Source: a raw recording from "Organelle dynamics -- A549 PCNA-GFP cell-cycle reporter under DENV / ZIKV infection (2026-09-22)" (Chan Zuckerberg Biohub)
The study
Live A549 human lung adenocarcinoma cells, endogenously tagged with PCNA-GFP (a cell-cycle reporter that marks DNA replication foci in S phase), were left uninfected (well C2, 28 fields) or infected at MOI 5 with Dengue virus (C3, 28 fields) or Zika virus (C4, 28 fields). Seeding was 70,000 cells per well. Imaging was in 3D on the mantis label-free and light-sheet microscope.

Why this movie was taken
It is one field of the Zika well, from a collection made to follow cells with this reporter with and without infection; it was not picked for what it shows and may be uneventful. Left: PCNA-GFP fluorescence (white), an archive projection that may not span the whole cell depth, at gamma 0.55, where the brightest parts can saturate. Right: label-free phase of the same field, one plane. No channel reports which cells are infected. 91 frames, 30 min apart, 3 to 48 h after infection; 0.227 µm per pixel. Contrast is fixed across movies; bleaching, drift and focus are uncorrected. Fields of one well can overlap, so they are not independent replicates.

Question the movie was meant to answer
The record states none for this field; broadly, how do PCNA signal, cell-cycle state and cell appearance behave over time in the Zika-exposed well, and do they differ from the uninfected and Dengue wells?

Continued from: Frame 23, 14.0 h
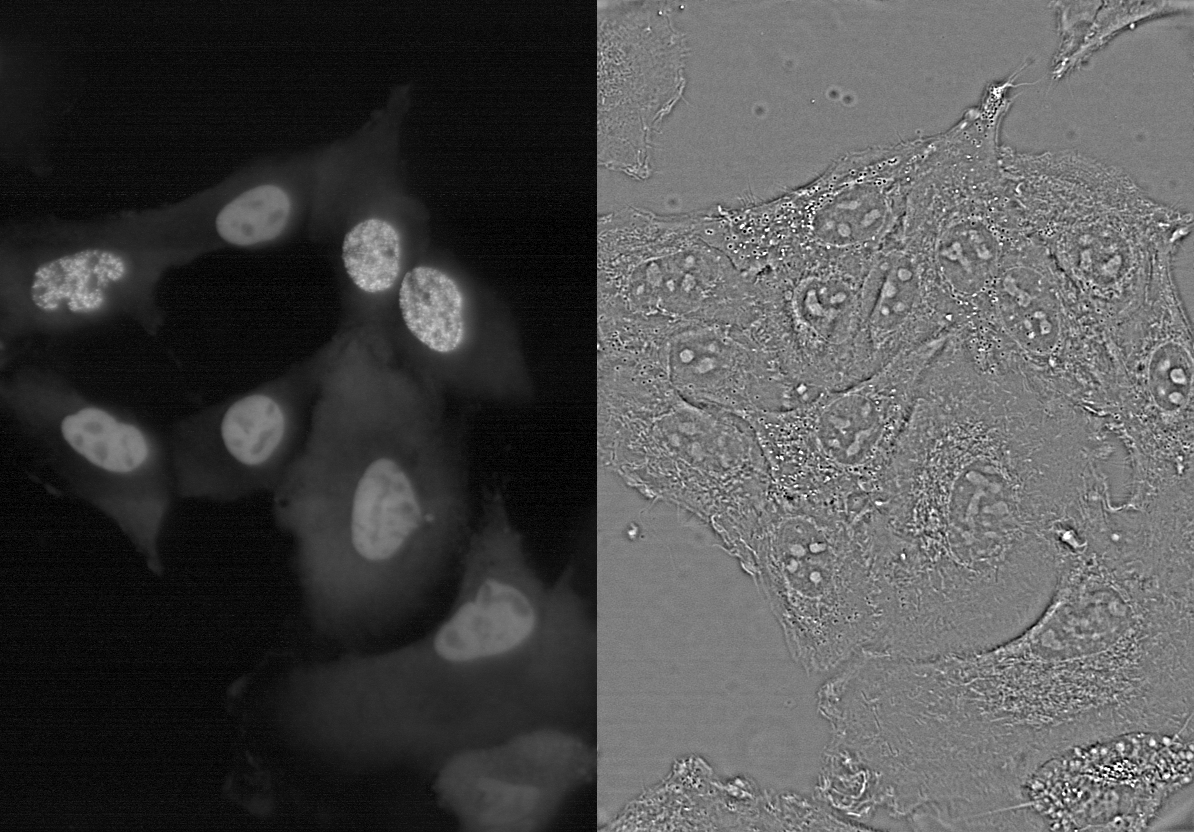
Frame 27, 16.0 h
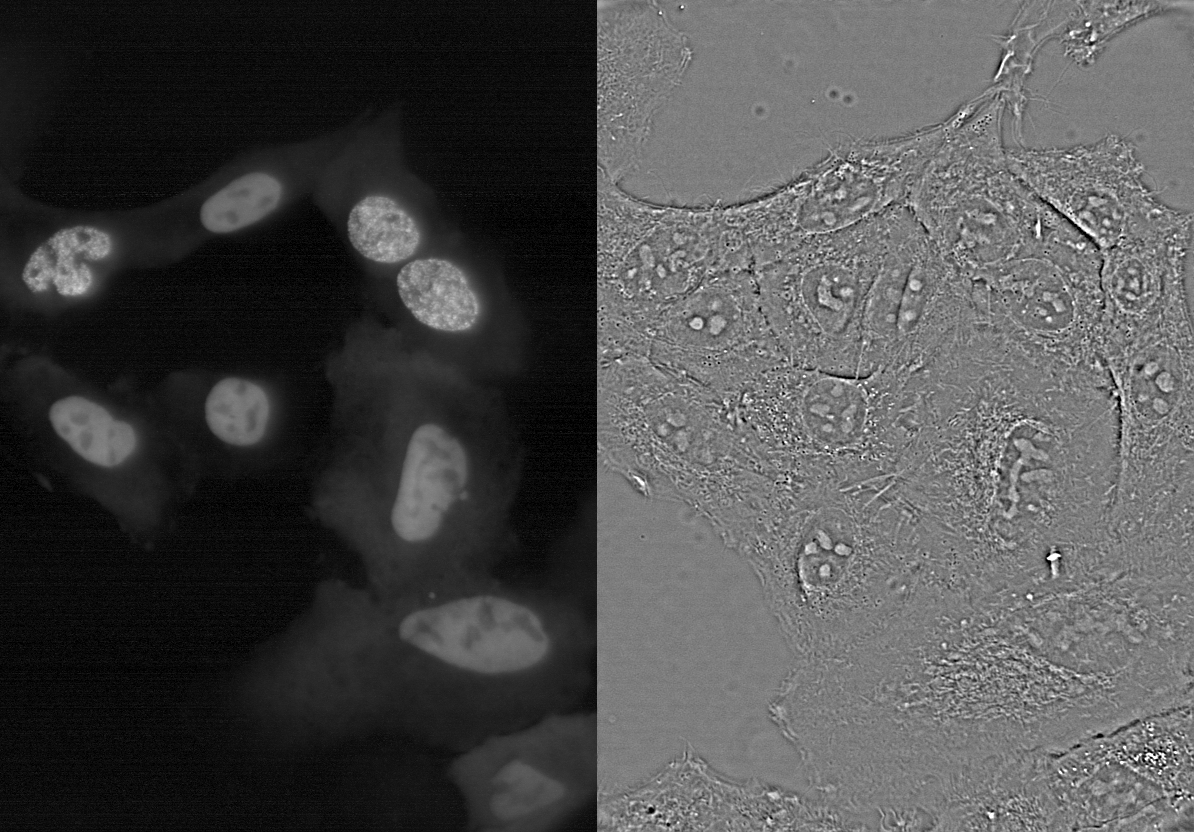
Division continues at about 15 h in this Zika-exposed field. A PCNA-dark cell at the cluster's outer margin rounds up by 14.5 h, cleaves by 15.0 h and leaves two flat cells with nucleoli by 16.0 h.

The large cell's daughters settle into G1. Their nuclei still lack foci and stand out more from a dimming cytoplasm, consistent with continued import. The lower nucleus loses its indentation and becomes a broad oval by 15.0 h, probably as it expands and the cell flattens. The small PCNA-positive body keeps its place beside the other nucleus as that nucleus moves. At 14.5 h the envelope points toward it, favouring a nuclear bleb or tethered micronucleus over a free one.

The same three older daughters remain in S. The leftmost folds into a horseshoe about 3.5 h after S entry; its PCNA patches follow the fold and their contrast falls, fitting a move out of the clumped opening phase rather than late S. The adjacent pair keeps finer, widespread foci. The other three stay smooth about 12 to 13 h after division, so they have a long G1 or a pause, whose cause is unknown.

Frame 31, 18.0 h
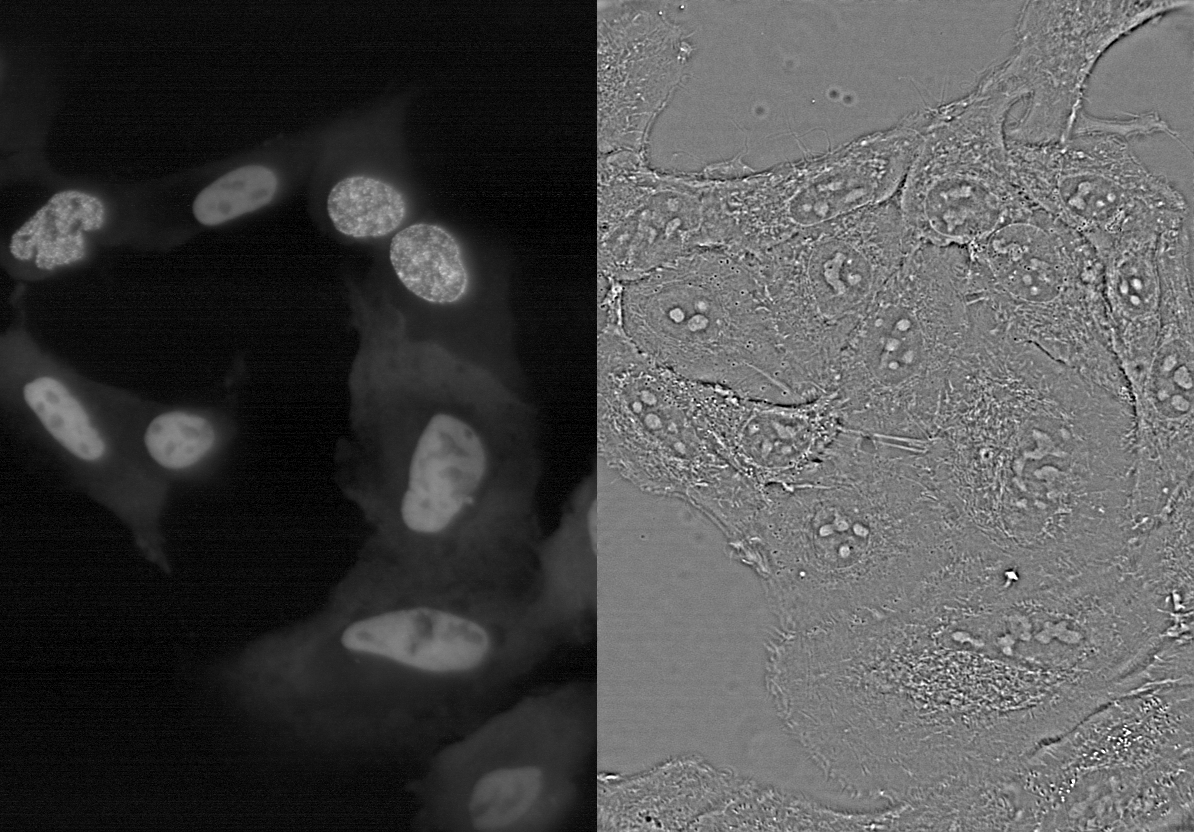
The S-phase cells keep replicating in order, while five labelled nuclei remain smooth. In the adjacent pair, PCNA foci increasingly outline the nuclear edge by 17.5 to 18.0 h, fitting a shift to mid S and peripheral heterochromatin about 8 to 10 h after their first foci. The leftmost nucleus, about 5.5 h into S, narrows its horseshoe cleft and its patches give way to smaller, more even foci, the course the pair followed earlier.

The three older smooth daughters are now about 14 to 15 h past division, still probably in a long G1 or a pause. The large cell's daughters, about 5.5 h out, also lack foci; the small PCNA body stays at the upper nucleus's edge.

The central smooth cell moves against its neighbour, leaving straight trailing fibres as its rear adhesions are pulled, so it is arrested neither in motility nor shape. At the lower edge, radiating fibres at 17.0 h, blebs at 17.5 h and a flat margin at 18.0 h suggest another division just outside view. No cell here shows clear cytopathic change.

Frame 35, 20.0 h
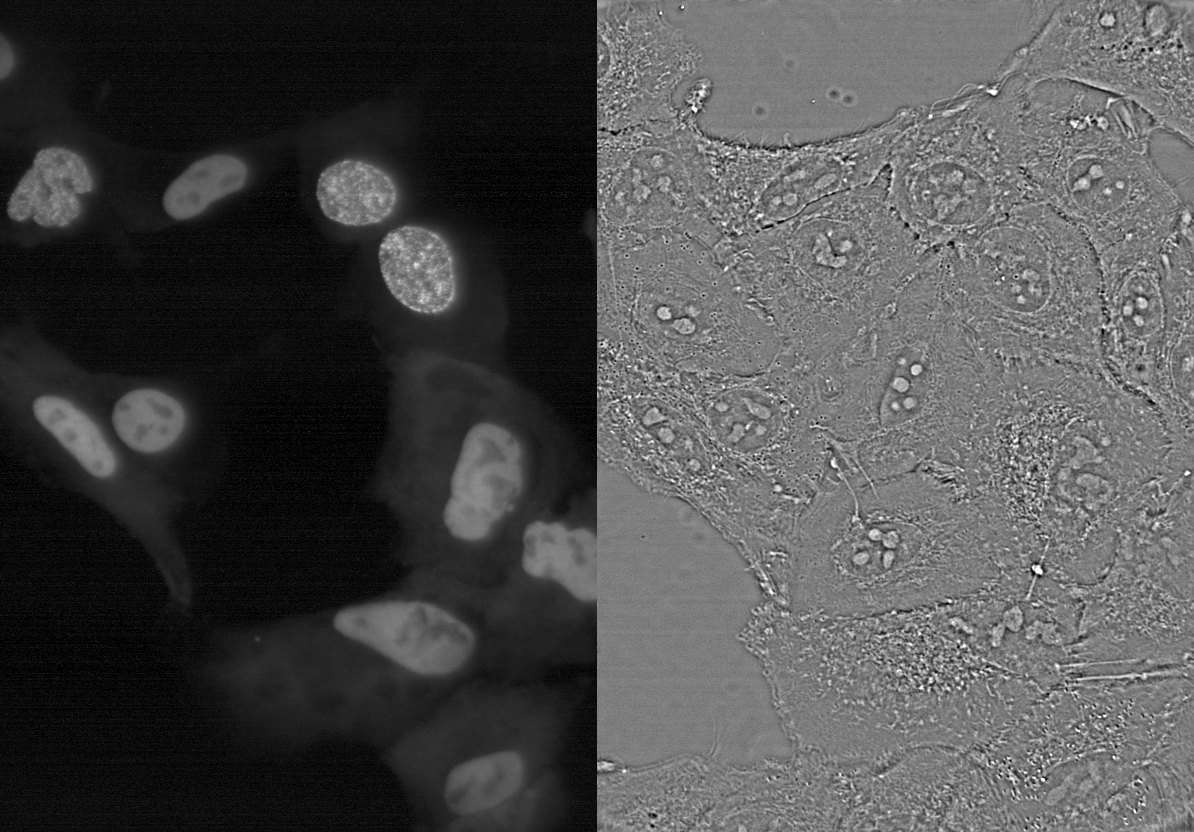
The older replicating cell moves deeper into S phase while the other two advance more slowly. In the adjacent pair, the lower nucleus gains a brighter rim and larger internal clusters, consistent with mid S and more peripheral heterochromatin being copied; the upper one changes little. The leftmost lobed nucleus has lost the bright patches of its opening phase but keeps many fine foci through 20.0 h, about 7.5 h after S entry. That fits early to mid S rather than clamp unloading at its end, and focus may contribute to the dimming.

The three older smooth daughters, about 16 to 17 h past division, and the large cell's daughters, about 7.5 h out, still lack foci. The central smooth cell moves closer to its neighbour and spreads by 18.5 h; its nucleus becomes rounder and broader, probably as the thinner cell flattens it, so this is not evidence of G2 growth.

A labelled cell with a lobed, smooth nucleus crawls in from the edge, and PCNA-dark cells extend into the upper gap. Migration continues without clear cytopathic change.

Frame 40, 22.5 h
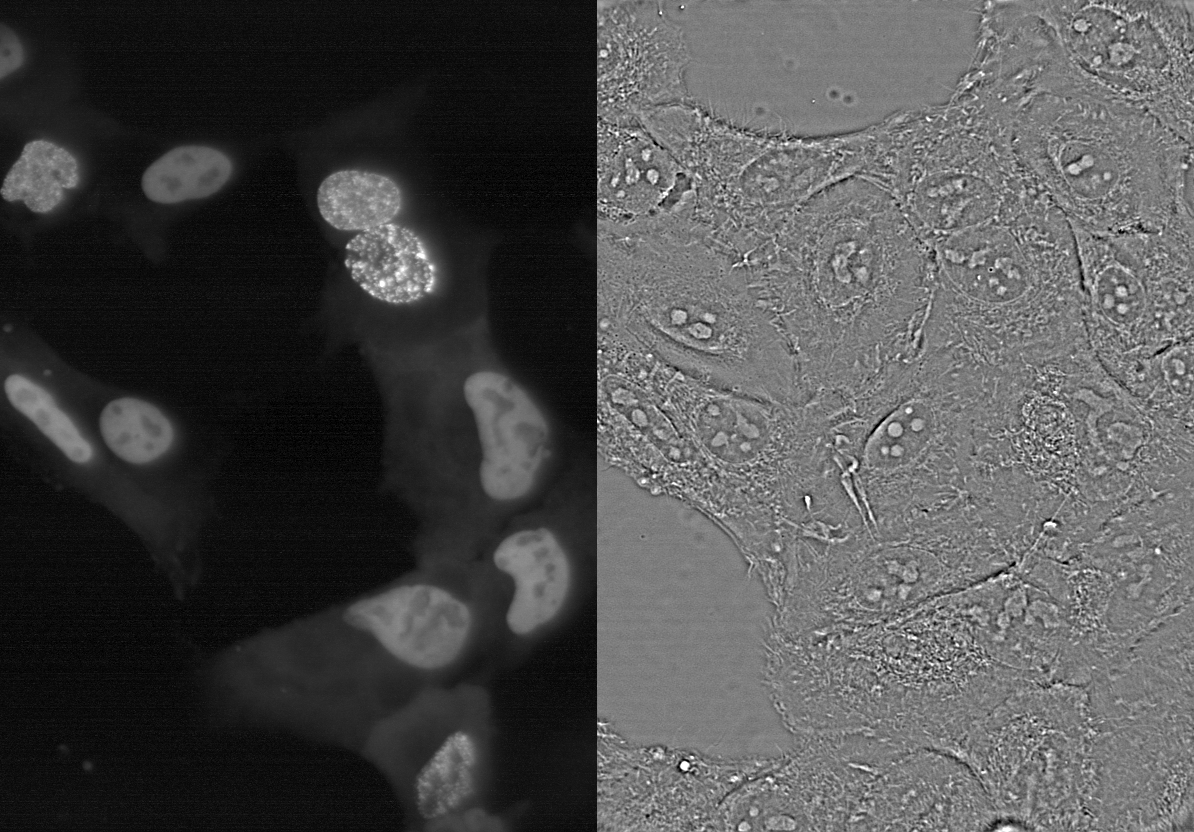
A new labelled cell enters S phase while the older S-phase cells keep replicating. The nucleus near the lower edge is smooth through 21.5 h, gains PCNA clusters at 22.0 h and has many by 22.5 h, so clamps were loaded within about one frame. It came from the edge division at about 12 h, giving a G1 of roughly 10 h. Its clusters look coarse, as they did in the other daughters at S onset.

In the adjacent pair, the lower nucleus gathers PCNA into fewer, much brighter clusters, many at its rim, consistent with mid-to-late S and heterochromatin replication. Its sister, which entered S about 2 h later, keeps weaker foci, so the two are out of step. The leftmost nucleus still has distinct foci. These three have now replicated for about 14.5, 12.5 and 10 h; slow forks, viral stress or imaging light could lengthen S, but this field alone cannot say whether it is lengthened.

The three older smooth daughters remain without foci about 19 h after division, as do the large cell's daughters at about 10 h. The small PCNA body stays at its nucleus's edge.

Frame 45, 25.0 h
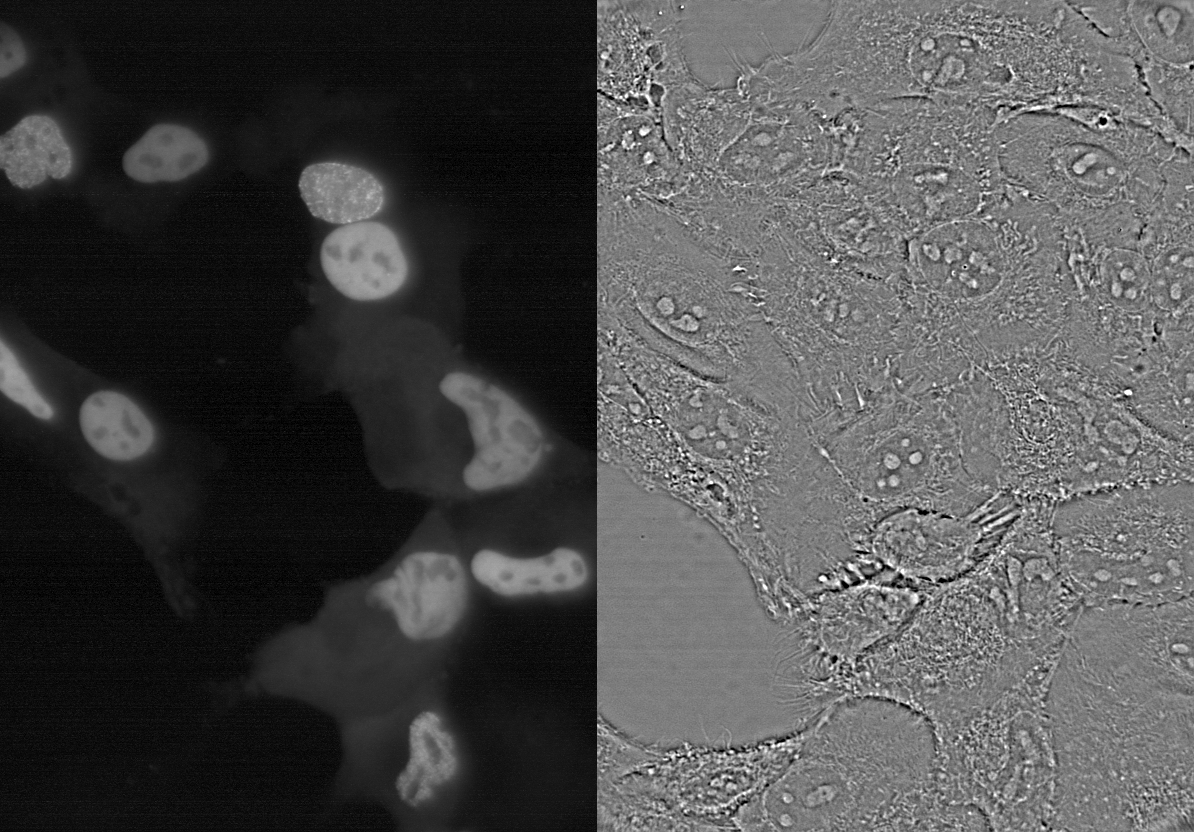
The lower nucleus of the adjacent pair completes S phase and enters G2. Its PCNA gathers into fewer, very bright clusters through 23.5 h, typical of late heterochromatin replication. By 24.0 h PCNA fills the nucleoplasm evenly, so most clamps unloaded within about one frame. A few spots beside nucleoli persist through 24.5 h, probably the last forks, and are gone by 25.0 h. Its foci were visible from 8.0 h, so S lasted about 16 h, while its nucleus nearly doubled in area from about 140 to 265 µm². Two uninfected cells from the same experiment spent about 12.5 and 18 h in S, so this length need not reflect Zika. The upper partner, the leftmost nucleus and the lower-edge nucleus keep replicating.

PCNA-dark cells still divide at 24 to 25 h. A central one retracts onto fibres at 24.0 h and by 25.0 h two smaller nuclei lie in its place; another, below it, contracts and appears as two bodies by 25.0 h, fitting cytokinesis. A lower-edge cell rounded at 24.0 h probably divides too.

The three older smooth daughters and the large cell's daughters still lack foci, about 21 to 22 and 12.5 h after division.

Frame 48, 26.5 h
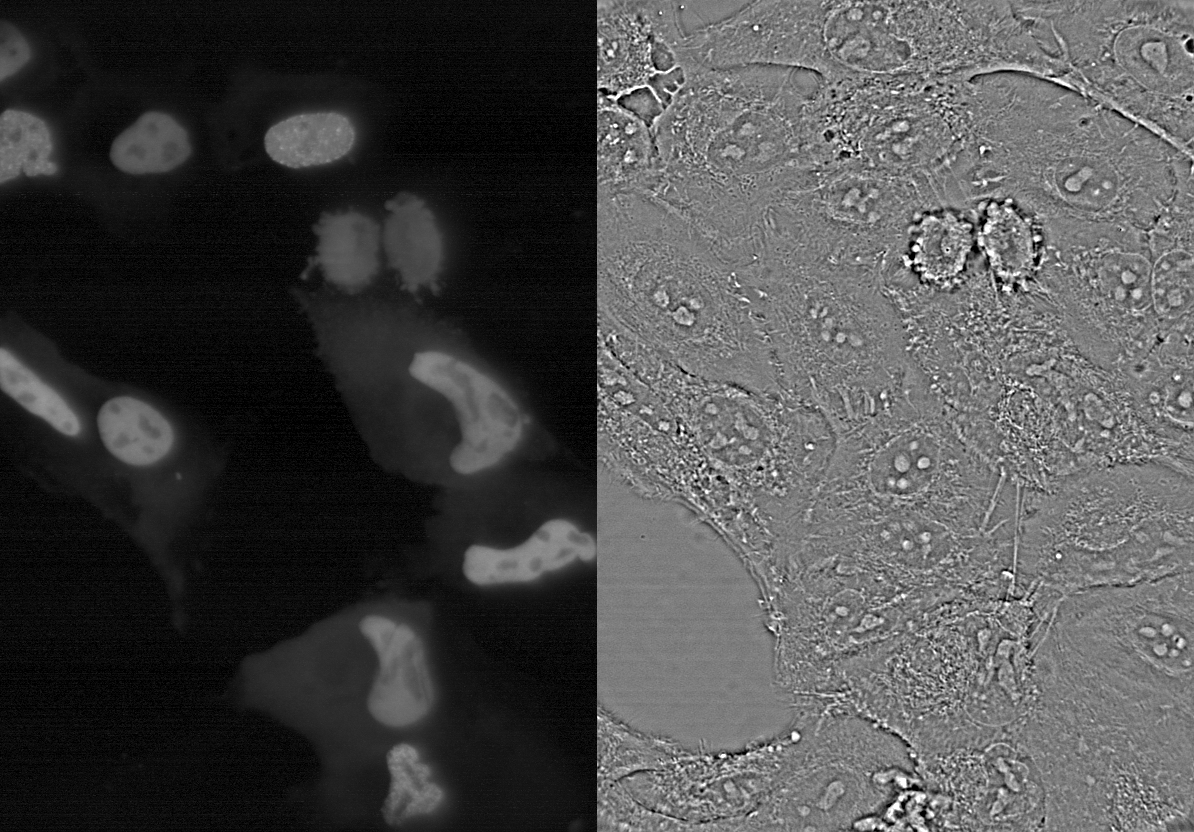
The lower cell of the adjacent pair divides, completing a full cycle inside this Zika-exposed field. Its PCNA is still nuclear at 25.5 h. By 26.0 h it fills a contracted body on retraction fibres, and a dark bar marks the metaphase plate, whose chromosomes exclude it. By 26.5 h two blebbing halves lie on either side of the former plate, with PCNA still diffuse, so anaphase and furrowing took about one frame. Visible G2 lasted about 1 to 2 h. Born around 4 to 4.5 h, this cell cycled in about 22 h. Its infection state is unknown.

Stress appears nearby. The lower large-cell daughter's smooth nucleus wrinkles and shrinks from about 340 to 210 µm² between 24.0 and 26.5 h. Where labelled cells meet at the upper left, phase-dark spaces that exclude PCNA open from 24.5 h and enlarge; they could be vacuoles or gaps between retracting cells.

The upper partner drifts away with sparser spots on a more even nucleoplasm, fitting late S. The leftmost nucleus fades toward smooth and the lower-edge one keeps foci. The PCNA-dark pair respreads by 25.5 to 26.0 h, confirming cytokinesis. A rough, refractile cell appears at the lower edge at 26.5 h: blebbing mitotic exit or death.

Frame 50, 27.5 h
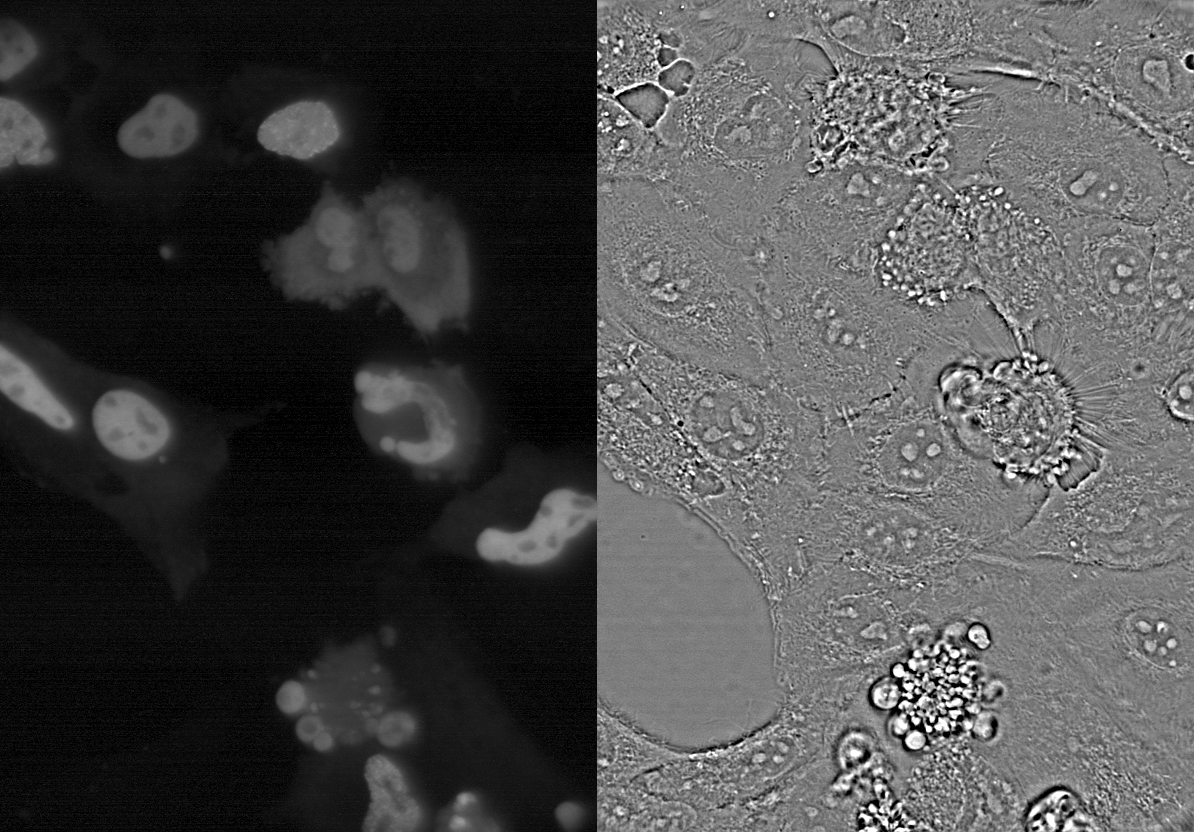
Cell death begins here, the first clear cytopathic change. The large-cell daughter whose nucleus had wrinkled is still flat at 26.5 h; by 27.0 h it has collapsed into a ball of round blebs, its nucleus gone and PCNA split among blebs and fragments. No daughter nuclei form by 27.5 h, so this is apoptosis-like death rather than mitosis; in apoptosis generally, caspases dismantle the nucleus and drive cortical contraction.

Its sister follows about half an hour later, rounding on retraction fibres with large blebs. PCNA remains enriched in a curled, bulging nucleus, arguing against mitosis. These sisters may share inherited stress or infection.

The adjacent pair's upper partner, its replication spots now faint and its cytoplasm pitted by PCNA-free spaces since about 26.5 h, also contracts at 27.5 h. With its nucleus still intact this is probably early death rather than mitotic entry. The rough lower-edge cell now bears round blebs, favouring death. Meanwhile the new mitotic daughters respread and rebuild PCNA-enriched nuclei. In other work, high-dose Zika leaves A549 cells apoptotic by 48 h (cited in PMC7349056); infection is unconfirmed here and phototoxicity remains possible.

